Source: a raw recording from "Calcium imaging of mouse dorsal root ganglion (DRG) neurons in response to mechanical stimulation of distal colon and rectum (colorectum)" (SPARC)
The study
The authors keep the mouse colorectum attached to its spinal nerves and DRGs ex vivo, stimulate it mechanically and chemically, and map which ganglion neurons respond.

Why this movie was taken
It is one of many recordings, collected across ganglia (T12 to S1) and mice to survey colorectal afferents; it was not chosen for its content. Shown is the S1 ganglion of a male, 14.8 weeks, saline group. VGLUT2 sensory neurons express GCaMP6f (brighter when calcium rises); only a small share serve the colon. The stimulus, read from the file name, is probably graded distension (15 to 60 mmHg); onset times are not recorded. Top: widefield fluorescence, reduced in size. Bottom: same field, aligned, showing each spot's rise over baseline relative to its surroundings (black none, white 5%), lightly smoothed in space and time. It hides field-wide changes; focus shifts, movement or debris can light it up, and rings or crescents when tissue shifts are probably dust. 175 frames, one in 12 kept, over about 35 s (timed from this mouse's other recordings); brief events can be missed. Scale unknown.

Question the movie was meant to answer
Do any neurons in this ganglion change calcium during colorectal stimulation, and if so which, when and for how long?

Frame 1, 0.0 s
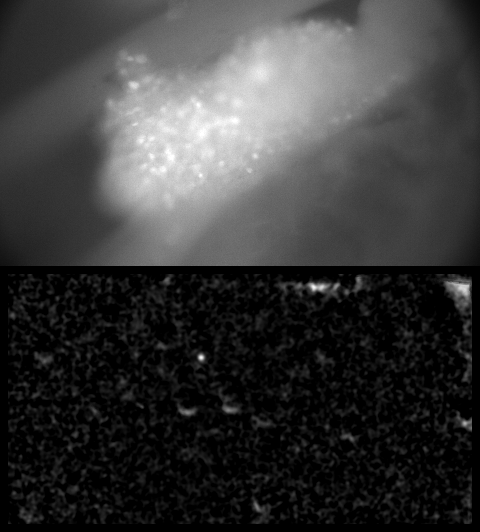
The S1 dorsal root ganglion houses the cell bodies of sensory neurons, each sending one axon branch to peripheral tissue and another to the spinal cord. A few innervate the colorectum. When distension stretches their endings, mechanically gated channels depolarise the terminal; spikes travel up the axon and invade the soma, where voltage-gated calcium channels open. GCaMP6f reports that calcium, so a bright transient stands in for firing, with rise and decay slower than the spikes. In other work, low-threshold afferents respond to mild stretch and high-threshold ones only near noxious pressures, which a 15 to 60 mmHg series would probably separate.

At the start, the ganglion holds many neurons with visible resting GCaMP6f fluorescence, packed most clearly at one end; the other end is hazier, probably because its cells lie deeper or out of focus. Raw brightness mixes expression, depth and resting calcium, so bright cells need not be active. One compact, soma-sized spot near the upper margin of the ganglion is already above its baseline, making it a candidate active neuron, spontaneous or already driven; a single frame cannot say which. The paired crescents within the ganglion are probably dust, and the patches at the field's edges follow tissue borders rather than cells. Otherwise the visible population is quiet.

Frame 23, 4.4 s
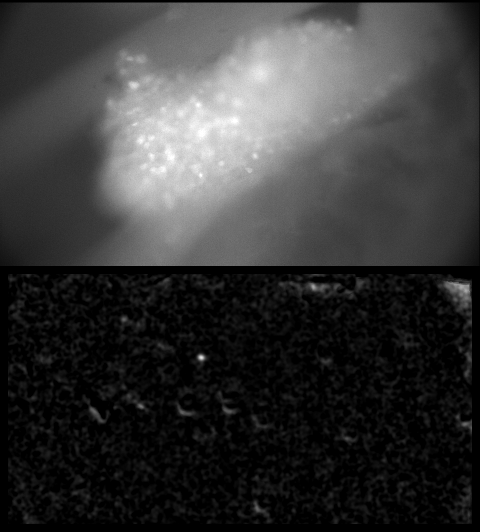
The same neuron near the ganglion's upper margin holds its calcium above baseline throughout these 4 s, its compact spot neither spreading nor clearly fading. A single spike's GCaMP6f signal would normally decay within 1-2 s in these somata (PMC6513768), so the plateau probably reflects repeated firing that keeps reopening soma calcium channels, or slow calcium clearance. Because the rise preceded the recording, it cannot be tied to distension; tonic spontaneous activity is likelier.

A neuron in the corner cluster begins a small calcium rise at about 3.6 s, as the ganglion is pulled aside for the first time. It holds about 2% above rest to 4.4 s while its bright neighbours do not brighten, so calcium entry fits better than displacement. The pull is probably the first inflation of the gut tugging on its nerves. It is held rather than springing back, and another graded-distension recording from this S1 ganglion starts moving at about the same time, whereas its shear-flow recording shows only fast, repeated jerks. The published protocol starts at 15 mmHg (PMC6513768), so this may be a low-threshold afferent, though a single onset could be coincidence. The thin streaks along the packed end change with the pull and follow no cell outline.

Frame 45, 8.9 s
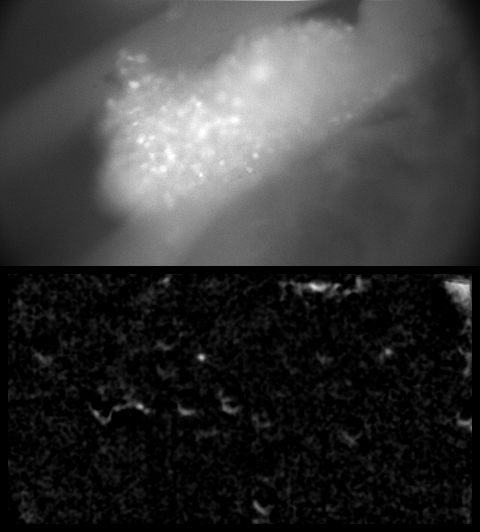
The corner-cluster neuron ends its first calcium rise. It stays raised until about 6 s and is back near rest by about 7.2 s, while the ganglion remains pulled aside and is even drifting slightly further. A displacement signal should have persisted, so brief firing at the start of the stretch, followed by adaptation and calcium clearance, is more likely.

The ganglion springs back between about 8.2 and 8.9 s. The pull lasted close to 5 s, the length of each pressure step in the published protocol (PMC6513768), so it was probably one distension step followed by its release.

A second candidate neuron appears on the lower margin of the hazier end. Its calcium climbs from about 7.2 s, over a second before the release, and peaks near 8.7 s as a compact spot. That lead favours firing late in the stretch, although the return to position may add to the peak.

The neuron near the upper margin keeps its calcium raised, slightly weaker, with no step at the pull or the release. It gives no sign of a distension response. The streaks now join into a thread crossing the ganglion's edge, probably a debris fibre.

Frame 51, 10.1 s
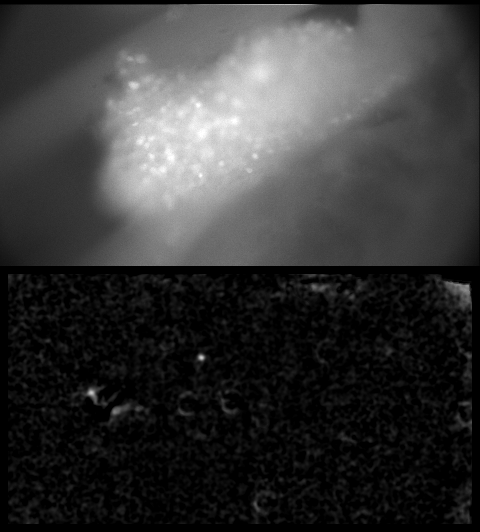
The second candidate neuron, on the lower margin of the hazier end, loses about half its signal over some 1.4 s. Its compact spot peaks near 8.7 s, dims steadily and is faint but still present at 10.1 s. Most of this fall comes after the ganglion has settled back into its resting position, while tissue borders and dust crescents stay nearly constant, so calcium clearance after a short burst fits better than movement. The slow decline suggests more than one spike, since one spike's signal clears within 1-2 s.

The ganglion is then pulled aside again at about 10.1 s, abruptly and further than before. This is probably the next, stronger inflation, coming about 1.2 s after the first pull was fully released. No neuron has yet risen in answer to it by 10.1 s.

The neuron near the upper margin stays raised through both the rest and the new pull, which argues against simple displacement and against control by gut pressure. The thread fades, then reappears displaced and reshaped at 9.9 s, supporting moving debris.

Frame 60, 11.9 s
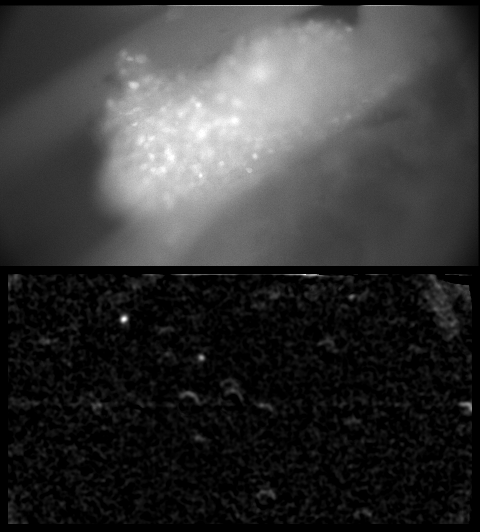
The corner-cluster neuron begins a much larger calcium rise, the clearest onset so far, about 0.2 s after the second pull on the ganglion. It is absent at 10.1 s, visible by 10.3 s, and climbs to about 7% above rest by 11.3 s, where it stays. A single spike raises GCaMP6f within about 0.1 s, so a climb lasting a second probably reflects summed calcium from a spike train. Its bright neighbours stay quiet under the same displacement, which makes focus an unlikely cause. The same cell rose weakly at the first, smaller pull, so two onsets now match two probable distension steps. A colorectal afferent driven by gut stretch is the best explanation, though the stimulus is inferred only from the movement.

The persistently raised neuron starts to dim from about 11 s with no matching event. The lower-margin cell decays towards background. A faint spot at the hazier end's upper edge returns with the pull, as it did with the first, so displacement is likely. Only one cell clearly answers this step; broad recruitment is absent.

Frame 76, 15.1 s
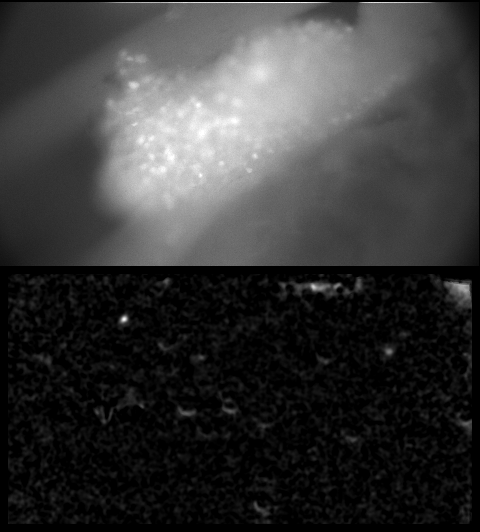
The corner-cluster neuron holds its calcium plateau through the whole second pull and on through its release, which begins at about 14.9 s. More than 4 s of raised calcium points to sustained firing during the probable distension step, with slow clearance or continued spikes bridging the release.

A neuron in the upper part of the packed end shows a small, brief rise midway through this step, from about 11.9 to 13.3 s with a maximum near 12.3 s. It reaches only about 1% and is diffuse, so one or two spikes are plausible but it barely exceeds what resting cells show.

A neuron on the lower margin of the hazier end begins another rise, faint from about 13.5 s and strong by 15.1 s. It starts over a second before the release, while crescents and borders are steady, so firing is more likely than displacement. It lies at the position of the earlier transient and is probably the same cell, again active late in a stretch.

The persistently raised neuron keeps fading gradually, while other resting cells do not, so its calcium is probably being cleared. The hazier end's upper-edge spot vanishes with the release, as displacement predicts.

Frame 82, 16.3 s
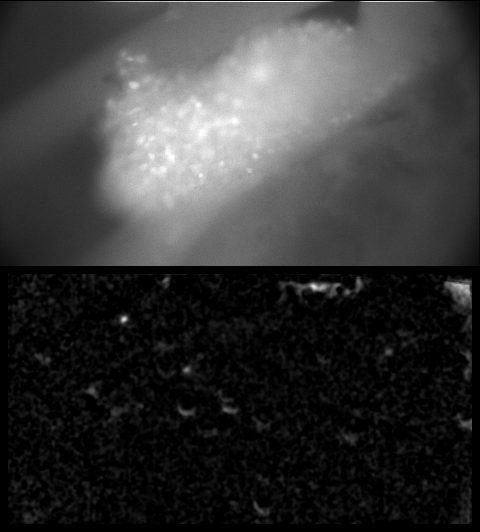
A neuron in the upper part of the packed end begins a calcium rise in the pause between two pulls on the ganglion. Its spot is absent at 15.7 s, barely visible at 15.9 s, and compact by 16.1-16.3 s, about 2% above rest. The tissue is back at its resting position and nearly still, so calcium entry with new spikes is more likely than displacement. Starting with the gut presumably relaxed, this rise is not a simple answer to inflation; a gut contraction, a delayed response or spontaneous firing could drive it. It lies near, but offset from, the last smear of the persistently raised neuron, so it is a different cell.

The lower-margin neuron of the hazier end peaks at about 15.5 s, just after the release, then loses about a third of its signal by 16.3 s. Gradual fading with the tissue at rest resembles clearance by pumps and buffers.

The corner-cluster neuron holds its plateau for more than a second after the release, so firing or calcium outlasts the stretch. The cells rise and fall on different schedules. The thread fades and a diffuse smudge appears nearby, probably drifting debris.

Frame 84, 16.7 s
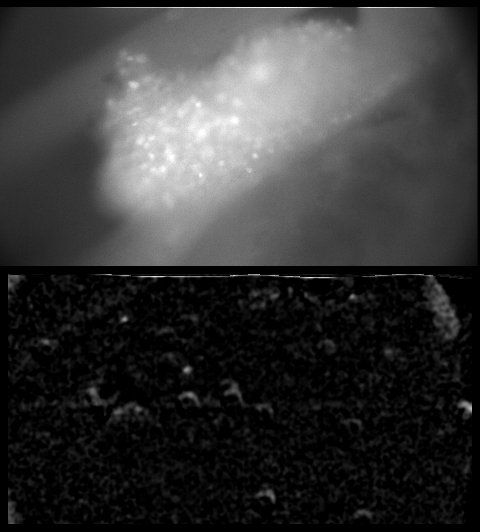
The ganglion is pulled aside a third time, further than at either earlier pull, probably by a stronger inflation. The newly active neuron in the upper part of the packed end keeps its calcium raised through it. Its compact spot stays in place relative to the ganglion and is as bright or slightly brighter by 16.7 s, although the nearby dust crescents flip from their lower to their upper edges. Calcium entry from continued firing is therefore the better reading, though the rise began before this pull and is still under 1 s old.

The corner-cluster neuron dims, slightly by 16.5 s and clearly by 16.7 s, just when a stretch-driven cell should fire harder. Its drive may have adapted, letting pumps and buffers clear calcium, but so abrupt a fall at the moment of the pull means a focus change may contribute. It gives no new rise to the third pull.

The neuron on the lower margin of the hazier end continues to fade to a faint smear. A faint spot returns at that end's upper edge with the movement, again favouring displacement. No group is recruited.

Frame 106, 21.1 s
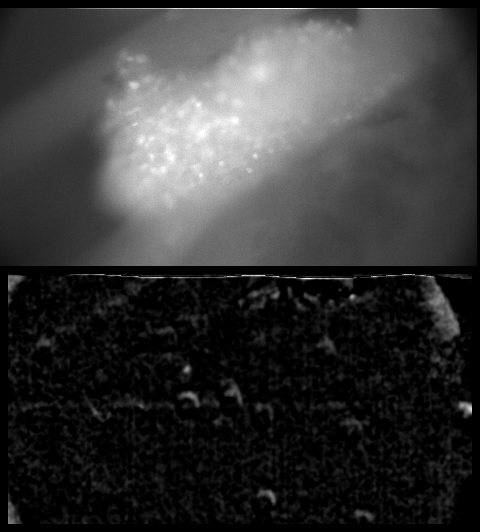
The neuron in the upper part of the packed end fires in separate bursts while the ganglion stays pulled aside. Its calcium falls by 17.5 s, recovers briefly at about 18.1 s and is almost gone by 19.3 s. It climbs again from about 19.5 s to a compact peak at 21.1 s. The displacement hardly changes through this interval, so the dip and the second rise are hard to explain by movement and are among the best evidence of activity so far. If the pull reports a pressure step, pressure is presumably steady too, so the bursts probably reflect the cell's own rhythm or contractions of the distended gut rather than pressure itself.

The corner-cluster neuron, after its sharp drop, fades slowly over about 3 s and is near background by 21.1 s. A gradual decline while the tissue is held steady favours slowing or ending of firing, with pumps and buffers clearing the calcium. Its silence during the strongest pull so far suggests adaptation or fatigue rather than coding of pressure.

One cell re-fires as the other recovers, so the two show no common drive. The hazier end's upper-edge spot persists with the displaced tissue, still favouring displacement.

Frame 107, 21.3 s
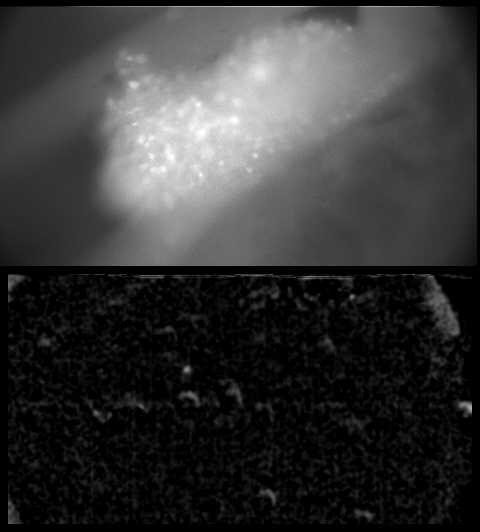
The neuron in the upper part of the packed end holds the calcium of its second rise, with its compact spot about as bright as 0.2 s earlier. Its calcium entry and removal are probably near balance at the top of a burst. An interval this short cannot separate continued spiking from the slow early decay of GCaMP6f, which would still glow after firing had stopped.

The ganglion starts to slide back towards its resting position in this step, after almost 5 s held aside, so the third probable distension step is being released. The spot keeps its place and shape meanwhile, which again favours activity over displacement.

No other neuron joins it. The corner-cluster neuron and the lower margin of the hazier end remain near background, and the spot at that end's upper edge is slightly weaker, as expected when displaced tissue returns. One cell active alone gives no sign of a group response to this stretch.

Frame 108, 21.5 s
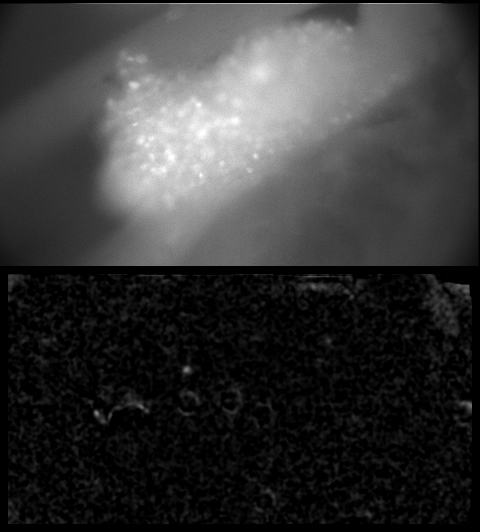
The neuron in the upper part of the packed end begins to lose calcium as the ganglion slides back. Its compact spot stays where it was and is only slightly dimmer, while the nearby dust crescents open into thin rings and the tissue-border signals weaken. A resting cell made bright only by displacement should have changed with them, so calcium from the second burst remains the better reading. Firing that slackens as the gut is released would look like this, but so would a burst ending on its own schedule.

The spot at the hazier end's upper edge nearly disappears in the same step. A neuron's calcium would rarely clear that fast, and the fall coincides with the return to position, so this strengthens the case for displacement rather than firing.

No other neuron shows a convincing rise. The movement fits the release of the third and largest pull so far, so it probably marks the end of a distension step, and no group of cells fires on release.

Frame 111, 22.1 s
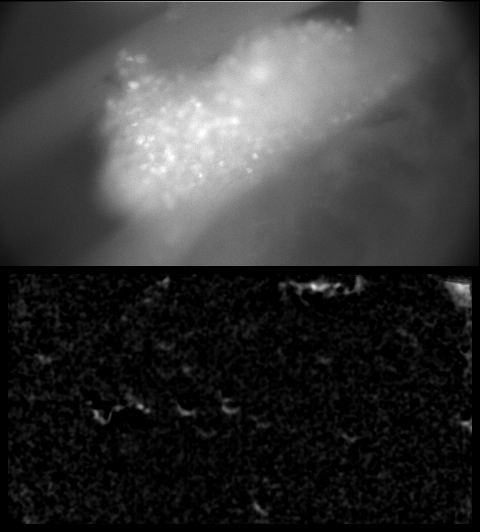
The neuron in the upper part of the packed end is losing its second calcium rise. Its spot is a little dimmer at 21.7 s, clearly weaker by 21.9 s and at about half its peak by 22.1 s. The ganglion makes most of its return before 21.7 s and then moves little while the fall continues. A focus change therefore explains it less well than fewer spikes, after which pumps and buffers clear soma calcium. The fall follows the start of the release closely, as expected if gut stretch was supporting the firing, although this cell's first burst had both begun and ended without any such change. The second rise has lasted about 2.5 s so far.

The beaded band along the hazier end's upper edge brightens as the tissue returns and follows its border, so it is displaced tissue rather than recruited neurons. A faint glow returns at the corner-cluster neuron, probably leftover calcium that the displacement had partly hidden. No other neuron shows a convincing rise.

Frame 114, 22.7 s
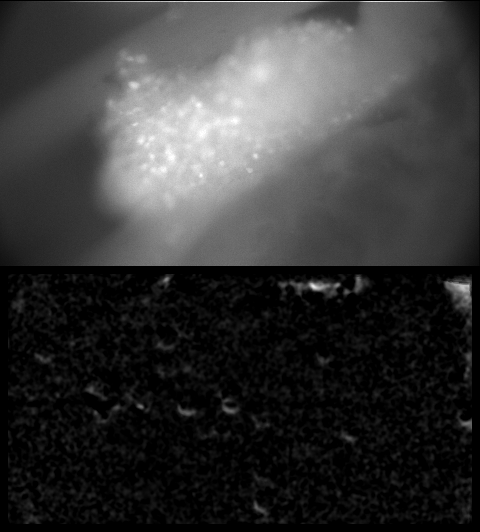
The neuron in the upper part of the packed end settles at a low residue of its second calcium load. It sinks a little further by 22.3 s and then holds about 1% above its earlier resting level through 22.7 s, against about 3% at its peak. Pumps and buffers have removed most of the calcium, but sparse spiking or slow clearance probably keeps it from returning fully to rest. There is no new rise while the ganglion lies near its resting position, with the gut presumably relaxed.

No neuron takes over. The corner-cluster cell keeps only a faint glow and the hazier end's lower margin stays at background, so this release, unlike the earlier ones, brings no rise from the lower-margin cell. A small bright bead among the packed neurons weakens, but it lies along the debris thread, which fades on one side and reappears on the other by 22.7 s, so moving debris explains it better than a cell firing. The ganglion is quiet in this pause between pulls.

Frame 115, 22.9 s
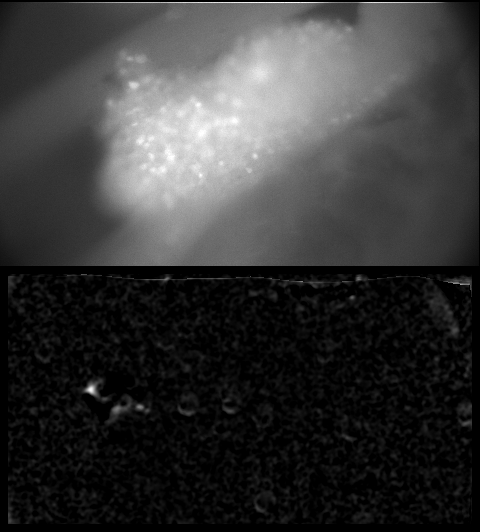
The ganglion starts to move again, about a second after the third pull was released, and no neuron has answered yet. The beaded band along the hazier end's upper edge is lost within 0.2 s, together with the neighbouring border patch, as the dust crescents thin into faint rings. Soma calcium would rarely clear that fast across a whole row of cells at once, so this all-at-once loss confirms that the band was displaced tissue rather than recruited neurons. The timing matches the earlier spacing of the pulls, so this is probably the start of a fourth distension step.

A tiny spot left on that edge appears with the shift, where bright resting cells lie, so it is probably displacement too.

At the packed end's outer edge, an irregular bright patch flares beside dark gaps, along the path of the debris thread. It also flared at the starts of the second and third pulls, so debris jerked by the movement is more likely than a firing soma. The upper packed-end neuron keeps only its low residue and the corner-cluster neuron is at background.

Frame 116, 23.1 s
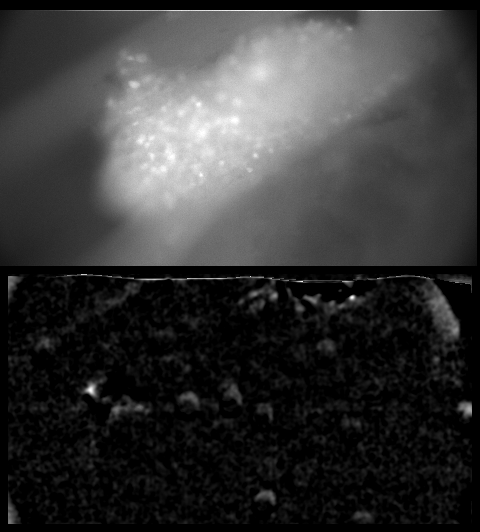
The ganglion is pulled aside further than at any time before, by roughly a soma's width, and no neuron has yet risen in answer. Within 0.2 s the dust crescents flip and fill in, including marks outside the ganglion, while border patches at opposite sides of the field brighten together. Calcium entry into individual somata would not change cells, dust and bare surroundings at once. As the fourth and largest in a regular series of pulls, this is probably the strongest distension step, nominally 60 mmHg in the published protocol (PMC6513768).

The tiny spot on the hazier end's upper edge becomes bright and compact, like a soma. However, it lies on a bright resting cell, and it has grown with each larger pull and vanished with each release, so it reports displacement.

Cells on that end's lower margin look blurrier in the raw view, suggesting that focus also changes and could hide a weak transient. The corner-cluster neuron stays at background and the upper packed-end neuron keeps only its low residue.

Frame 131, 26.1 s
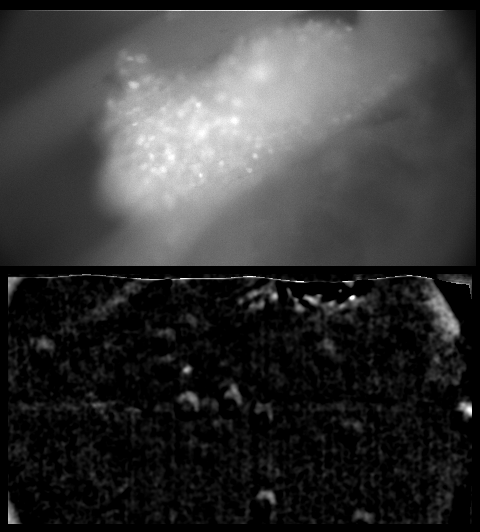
The neuron in the upper part of the packed end begins its largest calcium rise soon after the strongest pull. Its calcium climbs from about 23.3 s, hesitates near 24.3 s, rises steeply from 24.9 s, peaks around 25.5 s at about 5% and is dimming by 26.1 s. The displacement barely changes during the steep climb, and resting cells shift by about 1% or less, so a growing spike train explains it better than movement. Its rise is largest during the largest pull and it was silent in the first, as expected of an afferent recruited at higher pressures; in published work nearly half of S1 colorectal afferents respond only to noxious distension (PMC6513768).

A rival reading is rhythm. Counting the faint rise at 12.3 s, its peaks have come about 4.4 s apart, a shorter interval than the roughly 6.5 s between pulls, and one began in a pause. Gut contractions or intrinsic bursting could set that pace, with stretch only raising its strength.

The spot on the hazier end's upper edge persists with the displaced tissue. The irregular patch at the packed end's outer edge disperses, as debris would. No other neuron joins in.

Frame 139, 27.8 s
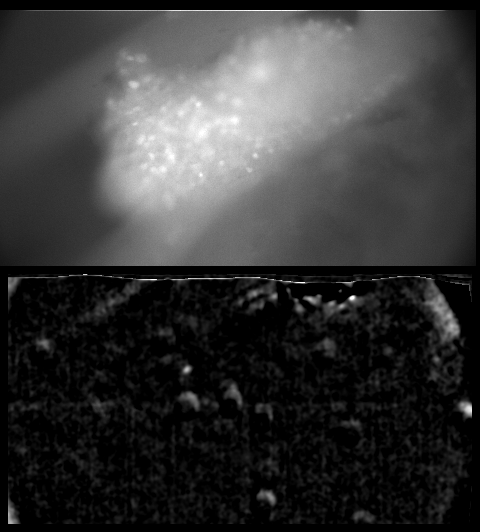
The neuron in the upper part of the packed end keeps its largest calcium rise going instead of clearing it. Its compact spot weakens to about 26.8 s, levels off, and is climbing again by 27.8 s, still well above half its peak. The ganglion is held steadily aside throughout, so displacement explains this poorly. Renewed spiking is probably topping up soma calcium as pumps remove it. A peak that relaxes to a plateau while the pull is held resembles a slowly adapting response to maintained stretch, the behaviour reported for pelvic muscular afferents (PMC6288476). The dimming at 26.1 s was therefore not the end of the activation.

A faint, soma-sized spot emerges on the lower margin of the hazier end from about 27.2 s, at the position of the earlier transients there. As before, it starts late in a held pull, before any release. It may be the same cell beginning to fire, but it is still weak and must grow or persist. The upper-edge spot remains steady with its displaced surroundings, and the corner-cluster neuron stays quiet, so few cells answer even the largest pull.

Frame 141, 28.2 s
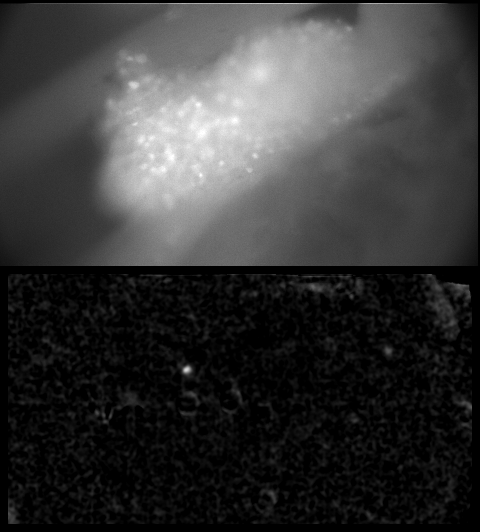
The neuron in the upper part of the packed end keeps its calcium raised, and briefly raises it further, as the ganglion springs back from its largest pull after almost 5 s. Its compact spot is brighter at 28.0-28.2 s, while the dust crescents collapse into thin rings and the tissue-border signals fade. A signal made by displacement should have faded with them, so continued or renewed spiking remains the better reading. If this return marks the release of pressure, the cell is firing on through it.

The candidate neuron on the lower margin of the hazier end passes its test of growth. Its spot strengthens by 28.0 s, as the release is only beginning, and stays compact afterwards, so it is probably a weakly firing cell, most likely the one active earlier.

The bright spot on that end's upper edge almost vanishes with its displaced surroundings, confirming displacement rather than activity. Two neurons are active together, but one started seconds before the other, so they do not show a common response to the release.

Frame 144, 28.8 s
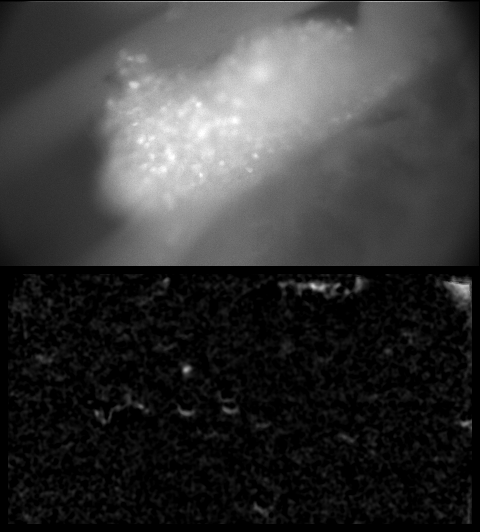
The weakly firing neuron on the lower margin of the hazier end loses about a third of its calcium rise but does not clear it. Its spot is a little weaker at 28.4 s and faint, though still present, at 28.8 s. The ganglion finishes its return early in this interval, when the dust crescents and the upper-edge border band brighten, and then holds nearly still while the spot goes on dimming. Partial calcium clearance as spiking slows fits better than displacement, although a small focus change in the return could contribute.

The neuron in the upper part of the packed end also dims, step by step, but remains clearly raised about 3.7 s after its steep climb. With the ganglion back at rest and the gut presumably released, this is activity outlasting the stretch: an after-discharge, slow clearance, or firing that never depended on distension. The two cells dimming together could reflect a shared drop in drive, slight defocus or chance.

The returning border band again follows the movement, and no further neuron is recruited.

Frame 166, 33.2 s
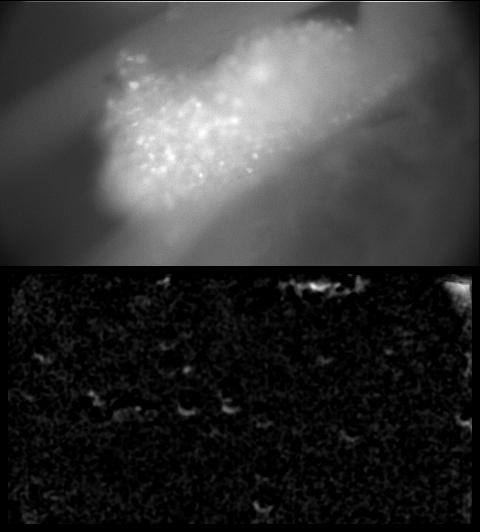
The neuron in the upper part of the packed end goes on firing irregularly with no pull on the ganglion. Its calcium recovers by about 29.4 s, dips at 30.2-30.4 s, is strong again at 30.8-31.0 s, then falls to a faint spot near 32.8 s and begins to recover at 33.2 s. Dust crescents and tissue borders stay nearly steady, so intermittent spiking that tops up soma calcium, with pumps and buffers clearing it between, fits better than movement. The uneven spacing breaks the 4.4 s rhythm seen earlier. Activity that continues for some 4 s after the last release means stretch alone does not set this cell's firing.

The neuron on the lower margin of the hazier end climbs again from its partial dip, is strongest around 31.0-31.4 s and is down to about half by 33.2 s. No pull accompanies this peak, so it cannot be a displacement signal, which supports reading its earlier rises as firing too. It peaks slightly after the other cell, so a shared drive is possible but not shown.

The thread breaks into irregular patches beside a dark gap, as shifting debris would. No further neuron joins.

